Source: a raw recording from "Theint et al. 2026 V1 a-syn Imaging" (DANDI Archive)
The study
Lewy body dementias involve alpha-synuclein aggregates in cortical neurons and impaired visual perception. The authors inject primary visual cortex (V1) of Thy1-jRGECO1a mice with alpha-synuclein pre-formed fibrils, which seed aggregates, or a control solution, and image the awake mice through a cranial window over the following months.

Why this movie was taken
It is one of many recordings made to compare spontaneous and visually evoked activity. This one is at 3 months after injection; the file does not say which injection the mouse got. Upper-layer V1, head-fixed. Left: jRGECO1a fluorescence (brighter when neurons and their processes fire; it does not report aggregates). Right: same field, dF/F over each pixel's 30th percentile, 0% black to +81% white; faint flickering grain is photon noise. By protocol, gratings in one of 8 directions were shown to the opposite eye for 1 s, with 3 s of gray between; onsets and directions are not in the file. The clip is 59.6 s of a longer recording, 150 frames, each averaging 4 raw frames (10 Hz raw, so 0.4 s per frame), rigidly aligned and smoothed; motion in depth remains and bleaching is uncorrected. Pixels 1.1 µm.

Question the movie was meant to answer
Which cells in this field change their fluorescence during grating viewing, when, and how strongly?

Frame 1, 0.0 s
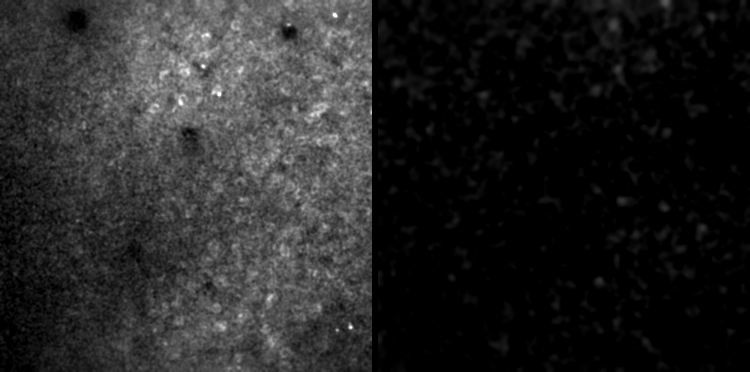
This is a patch of upper-layer V1 in an awake mouse, where Thy1-driven jRGECO1a labels mainly excitatory pyramidal neurons. Their somata appear as small rings, because the sensor largely fills the cytoplasm and spares the nucleus, and they sit in a diffuse haze of dendrites and axons, the neuropil. The round dark gaps are probably blood vessels diving through the plane, since blood carries no sensor. A few very bright specks may be sensor accumulated in lysosomes, which is known for jRGECO1a; they do not mark alpha-synuclein.

When a neuron spikes, calcium enters through voltage-gated channels, binds the sensor and brightens it within tens of milliseconds. In V1 of Thy1-jRGECO1a mice the signal then halves in roughly 110 to 180 ms [PMC6181368], so a cell that stops firing can be almost dark again one frame later. In mouse V1, each orientation-tuned cell typically prefers certain grating directions, and neighbours are largely intermixed in preference, so a grating should recruit a scattered subset. Aggregates could alter that recruitment or the spontaneous firing between gratings, though this mouse's injection is unknown.

At this moment the network is close to its resting level. Only faint, soma-sized patches rise slightly above baseline in dF/F, some possibly weak firing or the tail of earlier transients, others noise. No cell stands out as strongly active, and one frame cannot tell gray screen from grating.

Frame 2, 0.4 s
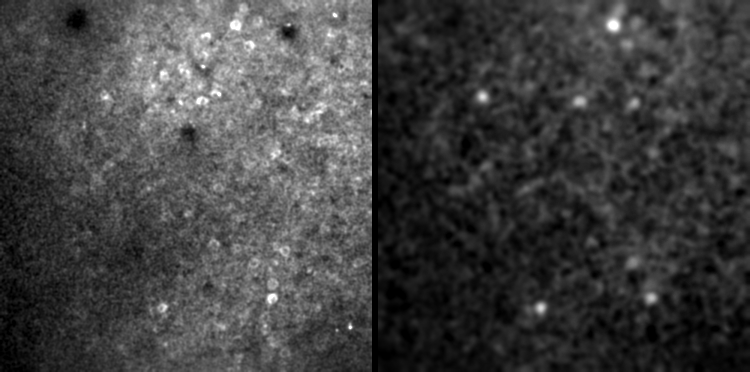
A sparse, scattered set of pyramidal neurons has begun firing, while activity rises more weakly throughout the surrounding neuropil. About half a dozen somata now stand well above baseline in dF/F, and several appear as crisp bright rings in raw fluorescence where they were faint 0.4 s earlier. The strongest, near the upper vessels, approaches the top of the dF/F range; others reach perhaps half to three-quarters of it. Such jumps within one averaged frame fit short bursts of spikes that load the cytoplasm with calcium faster than it can be cleared.

The active cells lie far apart among quiet neighbours, as expected if a grating recruited cells sharing a direction preference in mouse V1's intermixed map. The neuropil gains about 15% and probably reports calcium in many dendrites and axons at once, because the calcium-insensitive specks do not brighten with it, as they would if the illumination had changed. A spontaneous or arousal-driven event would look similar, so grating onset remains a guess.

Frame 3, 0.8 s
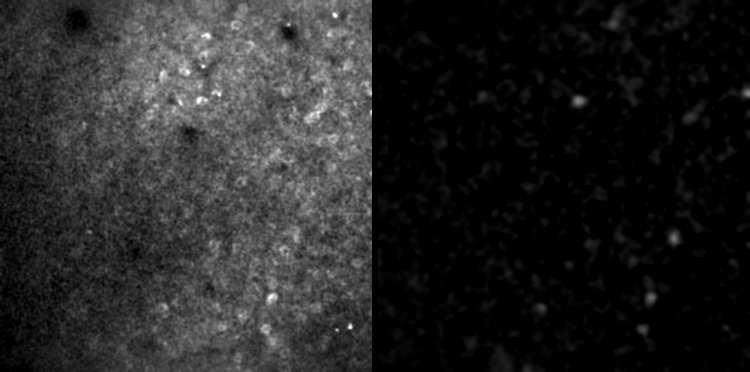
The activity seen 0.4 s earlier has largely collapsed, and only a few neurons still stand out. The strongest cell, near the upper vessels, falls from near the top of the dF/F range to barely above baseline. One upper soma keeps somewhat over half of its signal, as continued weaker spiking would allow, while a lower one dims by half. A few other somata, two in the lower half and one at the field's edge, have become brighter than before.

A loss this steep is what the sensor should show once firing stops. With a half-decay of 110 to 180 ms in these mice [PMC6181368], roughly 8 to 20% of a transient remains after 0.4 s. The neuropil also returns to about its starting level almost everywhere, so the dendrites and axons of many cells probably quietened together. The bright specks and the resting rings keep their places and brightness, which argues against a change of focal plane. The event was therefore a brief population burst of less than a second, though one rise and fall cannot show whether a grating caused it.

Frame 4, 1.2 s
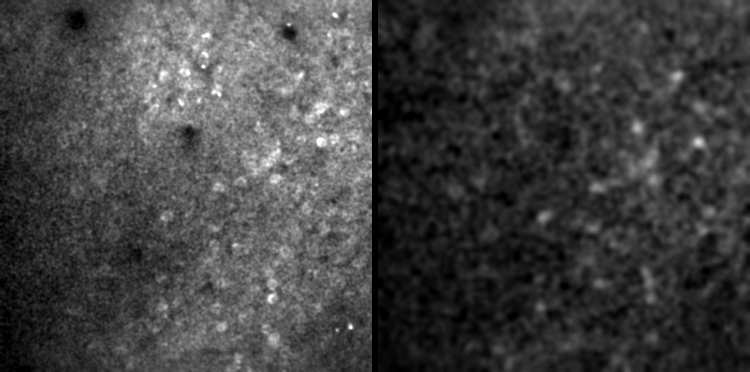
A different scattered set of pyramidal neurons now carries the strongest signal, and the neuropil is up again across nearly the whole field. Three compact somata on the side away from the dim edge rise from near baseline to roughly two-thirds to three-quarters of the dF/F range, and the brightest is a newly filled spot in raw fluorescence. Near them, a diffuse, elongated patch probably combines several weakly active cells with their dendrites. The upper soma that had kept its signal, and the one at the field's edge, lose theirs within 0.4 s, while one lower soma remains weakly raised.

Fresh bursts could load these new cells this quickly, and the sensor is fast enough for the old ones to go dark. The neuropil has now gone up, down and up in successive frames, by about 15% each time. The calcium-insensitive specks stay constant and the resting rings keep their pattern, so these swings probably report brief, shared bouts of input and firing rather than focus changes. Different neurons joined the two bouts, as expected if many cells are loosely coupled to a common drive.

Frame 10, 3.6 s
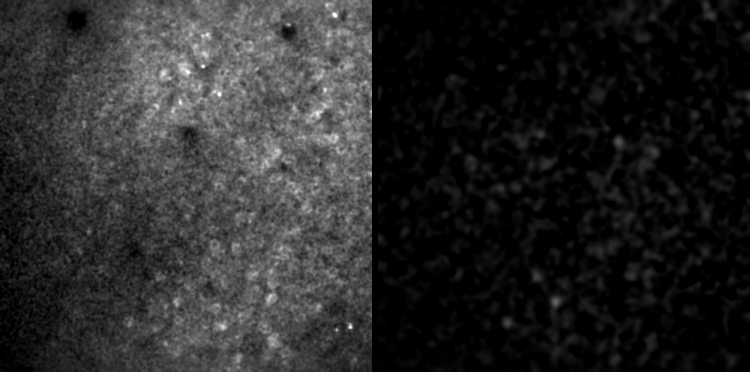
A few pyramidal neurons now hold their signal for about a second and then lose it together, the course expected of a sustained, shared drive. The clearest soma, near the field's edge on the side away from the dim region, jumps close to the top of the dF/F range within one frame at 2.4 s as its ring fills in raw fluorescence. It stays in place at about two-thirds of that peak at 2.8 and 3.2 s. Because the sensor would fade almost completely in one frame, this plateau needs continued spiking. A second soma below it lights up at the same moment and is still raised at 3.2 s. A cell bordering the dim region and one by the lower edge join at 2.8 s and last one more frame. This would suit a grating, which lasts 1 s, but cells could also coincide spontaneously.

By 3.6 s these signals are nearly gone and the neuropil is back near baseline. The resting rings and bright specks are unchanged, so drive to the whole group has probably stopped and calcium has been cleared, which this sensor can report within 0.4 s.

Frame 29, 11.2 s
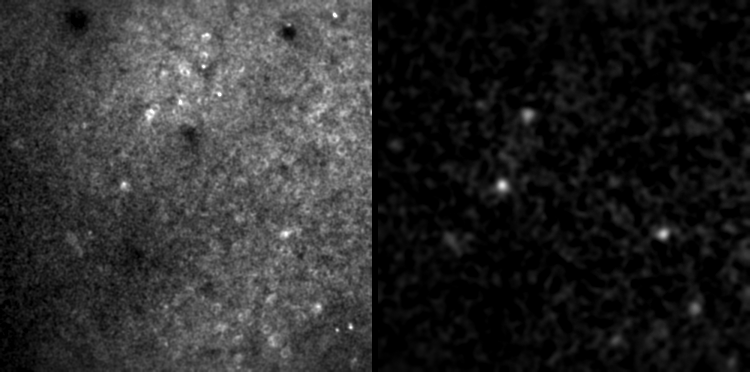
The neurons fire in sparse sets, and some of these sets now repeat. At 5.6 s a mid-field soma on the side away from the dim region saturates the dF/F range, and by 6.0 s several others on that side have joined it. At 6.4 s this group fades and the edge-side cell that fired at 2.4 s lights up again, exactly 4.0 s later, weakening through 7.2 s. After field-wide lows at 8.0 and 8.8 s, the neuropil rises again from 9.2 to 10.0 s.

From 10.4 to 11.2 s a third group is active for three frames. Its two strongest members are the soma below the edge cell and the cell bordering the dim region, which were also active together at 2.8 to 3.2 s. The edge cell itself is quiet this time. Now about four separate somata are active while the neuropil is near baseline, so this is local firing.

Onsets at 2.4, 6.4 and 10.4 s match the grating cycle, and a different mix of responders each time is what different directions would produce. Three cycles make grating drive likely, but the burst at 5.6 to 6.0 s comes between them and is probably spontaneous.

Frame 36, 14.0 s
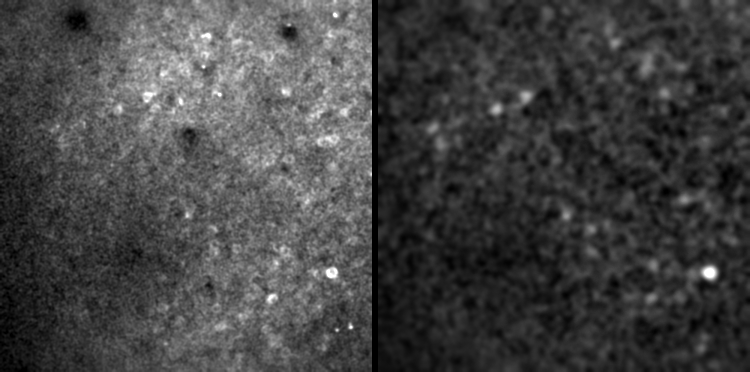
One pyramidal neuron in the lower field, on the side away from the dim region, fires the strongest burst of this stretch. It brightens at 13.2 s, saturates the dF/F range at 13.6 s and stays at the top now, still in place, though its raw signal has eased from a solid disc to a ring. That build-up over two frames fits a burst or run of spikes loading calcium faster than pumps can clear it. The separate somata of 11.2 s had mostly faded by 11.6 s and were gone by 12.0 s, about the pace this sensor allows once firing stops. At 12.4 s a brief volley followed in several upper somata, the strongest near the top of the range, and was over one frame later.

The neuropil is now up about 14% nearly everywhere, with two neighbouring upper somata and several weaker ones. The rise comes 4 s after the one ending at 10.0 s, so it may belong to the grating cycle. The strong neuron began earlier, during what that cycle would make gray screen, so its burst was probably spontaneous.

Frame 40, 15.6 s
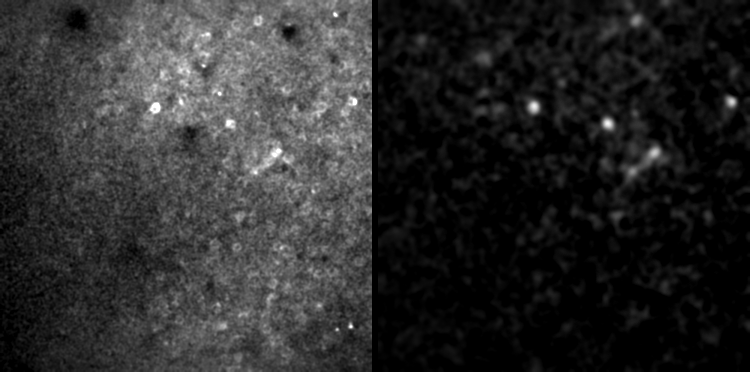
A new sparse set of pyramidal neurons fires at 15.6 s, just after the cycle's usual second of activity. That second was weak but present: the edge-side cell came on again at 14.4 s, 4 s after the onset at 10.4 s and 8 s after its own last response, and a lower soma joined it from 14.8 to 15.2 s. The strong neuron of 14.0 s had already dropped to barely above baseline at 14.4 s, a fall steep enough to mean that its firing stopped abruptly.

Now three separate somata jump from baseline, two of them to about four-fifths of the dF/F range, and their rings fill in raw fluorescence. Nearby, a bright body joined to a short oblique streak is probably a soma with its proximal dendrite, both loaded with calcium, though two adjacent cells could look alike. The neuropil stays near baseline, so this is not general brightening; local bursts fit best. They begin as the edge cell falls silent, so they could be spontaneous firing in gray, or a response to a grating ending.

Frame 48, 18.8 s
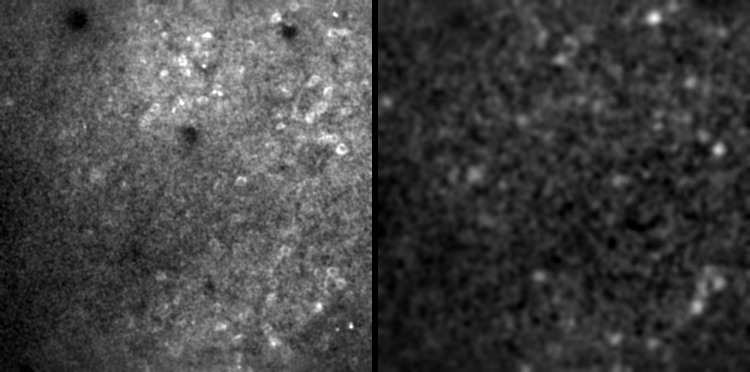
One pyramidal neuron beside the central vessel keeps firing after its companions fade: at 16.0 s it intensifies to the top of the dF/F range while the neuropil falls slightly. It is down to about half at 16.4 s and a faint patch by 16.8 s, a clean burst followed by calcium clearance. The oblique streak breaks into weak separate spots by 16.0 s, making two adjacent cells likelier than I suggested.

From 16.8 s the neuropil is raised and sets of somata alternate: a row of three, then several lower cells and one upper cell at 17.6 s. With this fast sensor, such turnover is what brief bursts in different cells look like. At 18.4 s the edge-side cell brightens again, 4.0 s after its last onset, and is stronger at 18.8 s, when a lower cluster also strengthens and an upper soma newly appears. The neuropil is already up at 16.8 s and higher at 18.8 s than at 18.4 s, so its rises are not tied to the cycle alone. The edge cell's return at 2.4, 6.4, 14.4 and 18.4 s is the better marker of grating drive.

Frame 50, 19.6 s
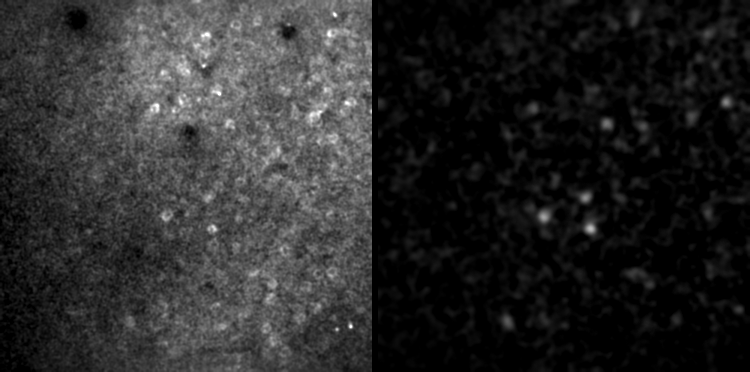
The pyramidal neurons complete another second-long response and then fall silent together. At 19.2 s the edge-side cell is still raised in place, the lower cluster weakens gradually, and a mid-field soma strengthens. The cell below the edge cell joins weakly. The upper soma of 18.8 s is lost within one frame, as a brief burst would be with this sensor.

By 19.6 s all of these have nearly vanished and the neuropil has dropped from about 12% above baseline to about 1%. The group was active for three frames, from 18.4 to 19.2 s, the same length as the groups at 2.4, 6.4 and 10.4 s, so the end of a 1 s stimulus explains the shared loss best. The vessels, bright specks and resting rings stay as they were. Three neighbouring somata below the central vessel now stand out instead; since the plane has not visibly changed, they are probably firing as the gray screen returns. One soma right of the central vessel is raised in place at both 19.2 and 19.6 s and spans the change.

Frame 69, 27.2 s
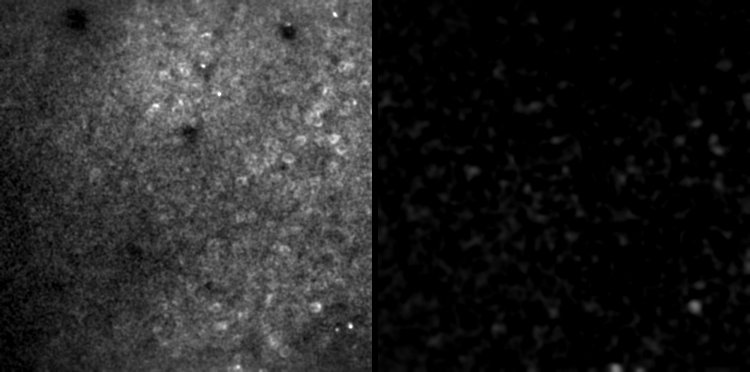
After near-silence from 20.8 to 21.6 s, a group of pyramidal neurons fires the strongest synchronous burst so far. A response-like set comes first: at 22.4 to 23.2 s the soma below the edge cell and the one bordering the dim region return, and a lower-edge cell peaks near the top of the dF/F range at 22.8 s. Then, from 24.0 s, the mid-field cell that led at 5.6 s saturates again, with the neuropil low. A cell above it saturates by 24.8 s, and at 25.2 s at least six somata on this side reach the top together. Several of them took part in the 6.0 s burst, so this looks like one co-active ensemble, probably spontaneous since it runs between the usual response times.

At 26.0 s the mid-field cell is still near the top while the others have dimmed. At 26.4 s it is lost and the edge-side cell comes on, again on the 4 s grid. The likely reading is that a grating cuts the ensemble off as it drives its own responders.

Now nearly all are quiet and the neuropil is about at baseline. One lower soma and one at the lower edge remain modestly raised.

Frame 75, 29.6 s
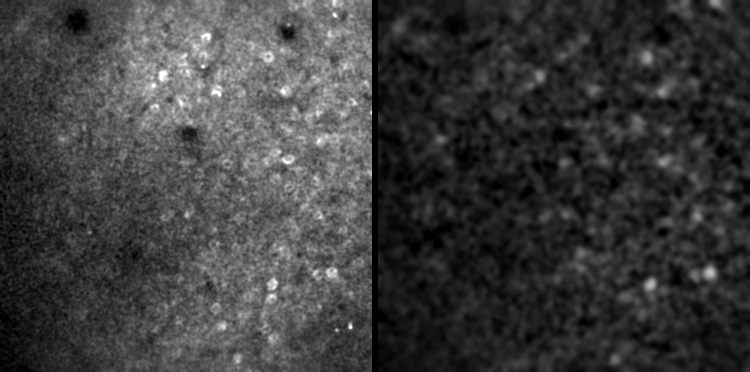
The pyramidal population passes from a quiet stretch into renewed activity. Through 28.4 s almost no cell rises above baseline, apart from two weak, single-frame signals at 27.6 s. At 28.8 s the neuropil lifts by about 10% across the field within one frame and several somata brighten, including a strong one at the field's edge and a short column in the lower field. The column's uppermost cell reaches about 70% of the dF/F range at 29.2 s and is only slightly dimmer now, still in place. With this fast sensor, a signal held over three frames means that spiking continued.

The edge cell is lost by 29.2 s, as after a brief burst. The lower-field neuron that fired so strongly at 13.6 s, and again with the ensemble at 25.2 s, lights up once more only now, so these cells share the rise without firing in unison.

The neuropil stays raised for three frames, which favours a population response or a change in arousal. It begins only 2.8 s after the 26.0 s rise, outside the usual response times, so it is probably spontaneous.

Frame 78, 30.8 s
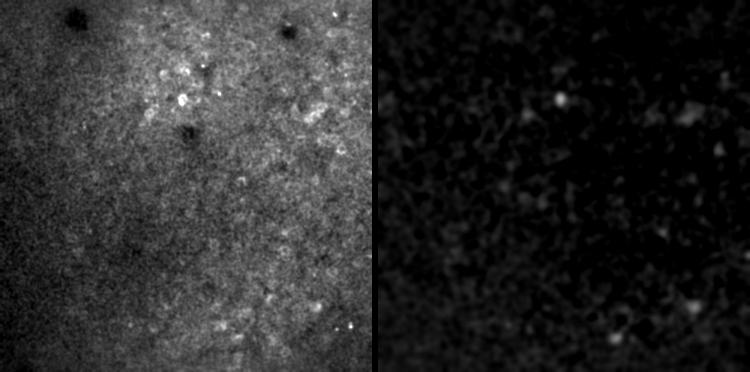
The pyramidal population's raised activity ends abruptly, and the recurring pair of responders comes on again. At 30.0 s the neuropil drops from about 12% to 2% above baseline and the sustained lower soma is lost in one frame, which this sensor can show when firing stops. The other lower neuron leaves only a weak trace in place. The neuropil does not peak at 30.0 s, as it did at 14.0, 22.0 and 26.0 s, so its rise does not accompany every cycle.

The somata do keep the cycle. At 30.4 s the edge-side cell and the soma below it brighten together, 4.0 s after the last onset and just as they did at 2.4 s, along with an oblique cluster of adjoining rings. By 30.8 s the edge cell has faded to a weak signal and its partner more so, while the cluster persists weakly, suggesting continued firing in several cells.

A soma just above the central vessel now reaches a little over half of the dF/F range, and two lower cells rise moderately, while the neuropil is back near baseline.

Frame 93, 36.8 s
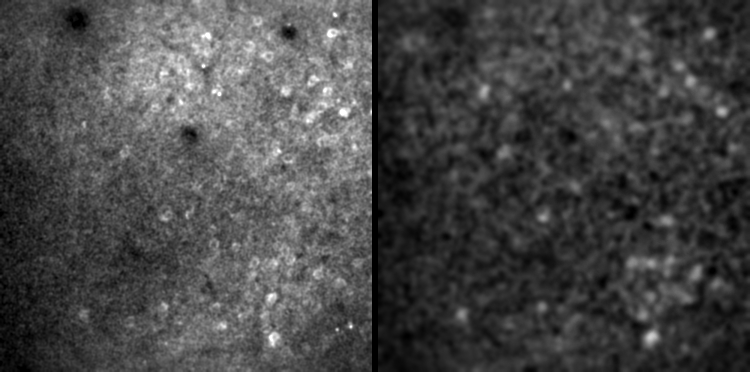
The pyramidal population goes almost silent, is briefly recruited as an ensemble, and then becomes broadly active. The soma above the central vessel loses its signal by 31.6 s, when the neuropil reaches its low. At 33.6 s the mid-field cell begins to rise, and at 34.0 s it saturates the dF/F range together with two other members of the group that fired at 25.2 s, while the neuropil lifts by about 10%. At 34.4 s the group has largely faded and the soma below the edge cell comes on weakly, with the edge cell fainter still. This again puts the ensemble just before the expected response and its decline at the response onset, as if the grating suppresses it.

By 36.0 s the neuropil is raised nearly everywhere, with scattered strong somata above it. It collapses at 36.4 s and is up again now, by about 16%, with a largely different set of cells that includes one at the lower edge. Two short bouts of shared drive, perhaps from arousal, fit better than one sustained rise.

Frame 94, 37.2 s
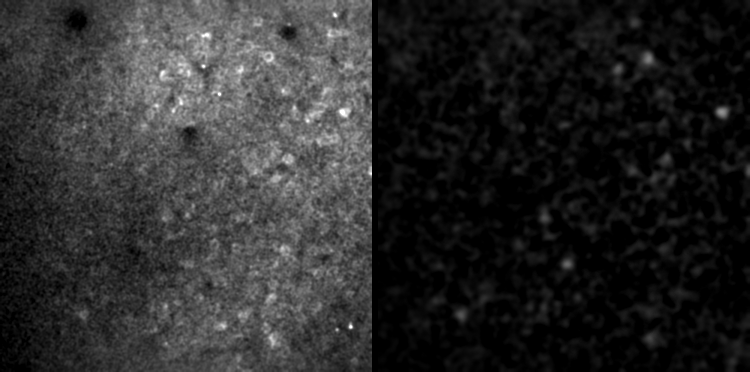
The pyramidal population's broad activity ends within one frame. The neuropil falls from about 16% above baseline to about 1%, the strong soma at the lower edge drops to a weak trace, and most of the other raised cells vanish. A half-decay of 110 to 180 ms in these mice [PMC6181368] allows this if firing stopped early in the frame, so the drop is compatible with a brief, shared bout ending. Right of the central vessel, a group of rings stays visible with little dF/F rise; these are probably resting cells, and they show that the plane has not moved much.

A soma near the field's edge is the exception: it stays filled in raw fluorescence and is only somewhat dimmer in dF/F, as continued firing would allow. One mid-field and one lower soma fade in place, compatible with clearance. Two upper somata and one in the lower field newly rise moderately. This bout falls outside the times at which the edge-side cell usually responds, so it is probably spontaneous or arousal-driven.

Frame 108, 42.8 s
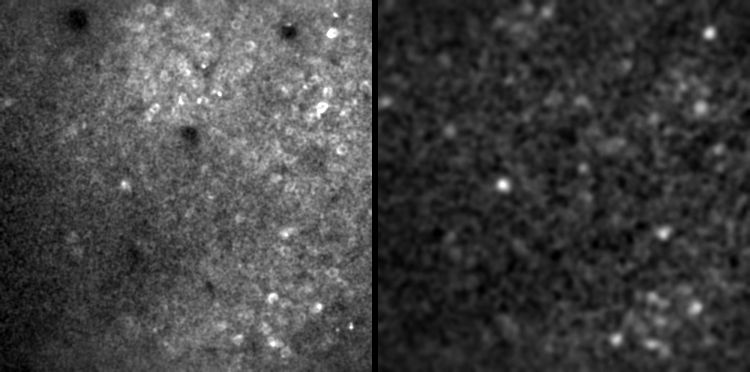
Two kinds of activity alternate: a recurring ensemble that builds up between responses, and sets of cells that take over on the 4 s cycle. At 38.0 s two upper somata near the field's edge, the mid-field cell and several lower cells rise together. At 38.4 s another mid-field soma saturates while most of the ensemble dims, though one upper member holds on. The mid-field cell returns at 40.4 s, saturates from 40.8 s while the neuropil stays low, and at 42.0 s its companions join, most brighter than at 38.0 s. These are largely the cells that fired at 25.2 s, so the group is a lasting ensemble rather than chance coincidence.

At 42.4 s the ensemble collapses, except for the uppermost edge cell, and a different group appears: the soma bordering the dim region and the one below the edge cell, with two lower cells. All four are strong now. The first two led the response at 10.4 to 11.2 s, 32 s or eight cycles earlier, so the same grating direction has probably come round again.

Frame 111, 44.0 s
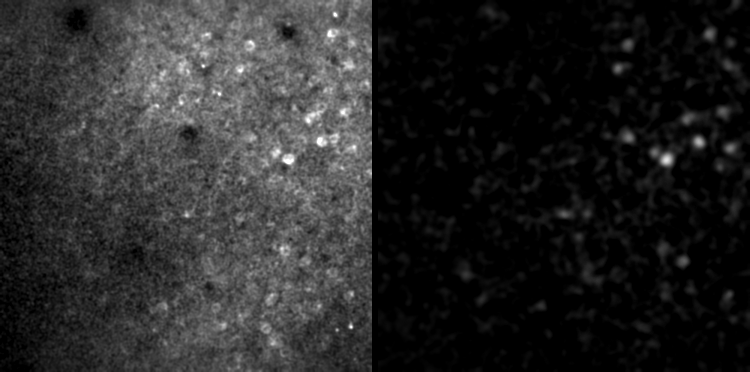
The grating-like response ends and two touching pyramidal neurons fire in turn. The soma bordering the dim region and the one below the edge cell hold their signal through 43.2 s, as continued firing requires, then vanish together at 43.6 s. That gives the response the same three-frame length as before, so withdrawal of drive explains the shared loss best.

At 43.6 s one of two cells right of the central vessel approaches the top of the dF/F range and fills in raw fluorescence, while its neighbour is already visible as a ring with a weaker signal. By 44.0 s the neighbour has filled and become the strongest cell, and the first has dimmed in place to well under half, about the pace of calcium clearance in these mice. Successive bursts explain this well. A third visible ring nearby also strengthens, and an edge-side soma that peaked at 43.6 s fades in place.

The first of the pair also fired at 15.6 s, likewise right after a response ended, so firing as the gray screen returns is possible. The neuropil sinks to about baseline by 44.0 s, so these bursts are local.

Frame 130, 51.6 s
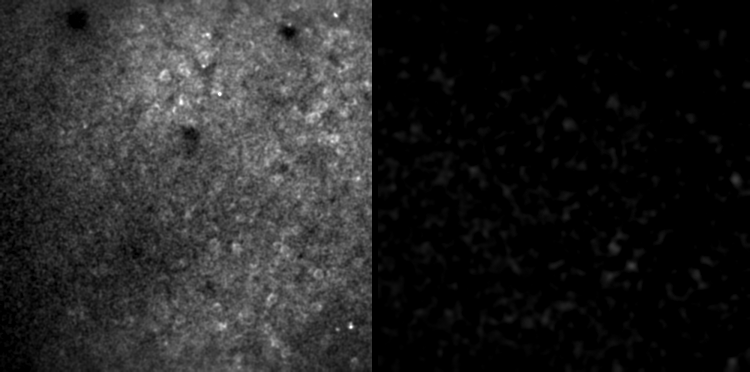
The pyramidal population alternates between cycle-locked responses and a strong return of the recurring ensemble. A cell near the lower edge is active from 44.4 s, reaching most of the dF/F range at 45.2 s and fading by 46.0 s, when one soma beside the central vessel and another toward the dim region fire a strong, single-frame burst.

The edge-side soma comes on at 46.4 s, fades through 47.2 s, is absent at 48.0 and 49.2 s, and comes on again at 50.4 s. It has kept this 4 s spacing since 2.4 s, with some cycles weak, which is difficult to explain without grating drive. Between its two responses the neuropil falls to its lowest level at 48.0 s, about 12% below baseline. The bright specks do not dim with it, so this is probably a true pause in activity. At 48.4 to 48.8 s the ensemble of 25.2 and 42.0 s erupts: at least four somata reach the top of the range, and a lower cluster persists to 49.2 s.

By 51.6 s the elongated pair bright at 50.4 s is still visible as rings without dF/F signal, so clearance after firing is plausible there.

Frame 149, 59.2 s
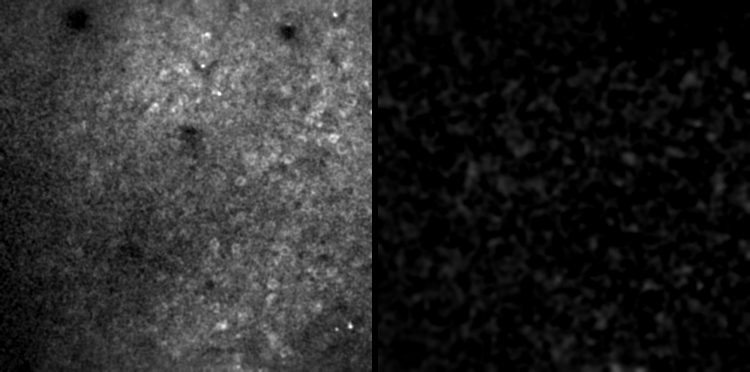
The pyramidal neurons go through further active phases, and a lower-edge cell repeats a response seen 32 s before. At 52.4 s a soma just above the central vessel saturates and stays near the top at 52.8 s, when other upper somata join and a lower soma fills in. That lower soma dims in place at 54.0 s and is gone by 55.2 s, as expected when pumps and buffers clear the calcium once firing wanes.

From 54.4 s the soma below the edge cell and the one bordering the dim region come on again, with the edge cell weaker. The lower-edge cell climbs through 54.8 s to about four-fifths of the dF/F range at 55.2 s. The same cells led at 22.4 to 23.2 s, eight cycles earlier, as eight directions shown in a repeating order would produce. An upper edge-side soma of the ensemble fires at 56.0 s, between responses.

The neuropil peaks at 54.0 and 58.0 s, each time one frame before a response is due. The response from 58.4 s is faint. Now no soma stands out, although rings right of the central vessel remain visible; those cells are in focus and probably quiet.

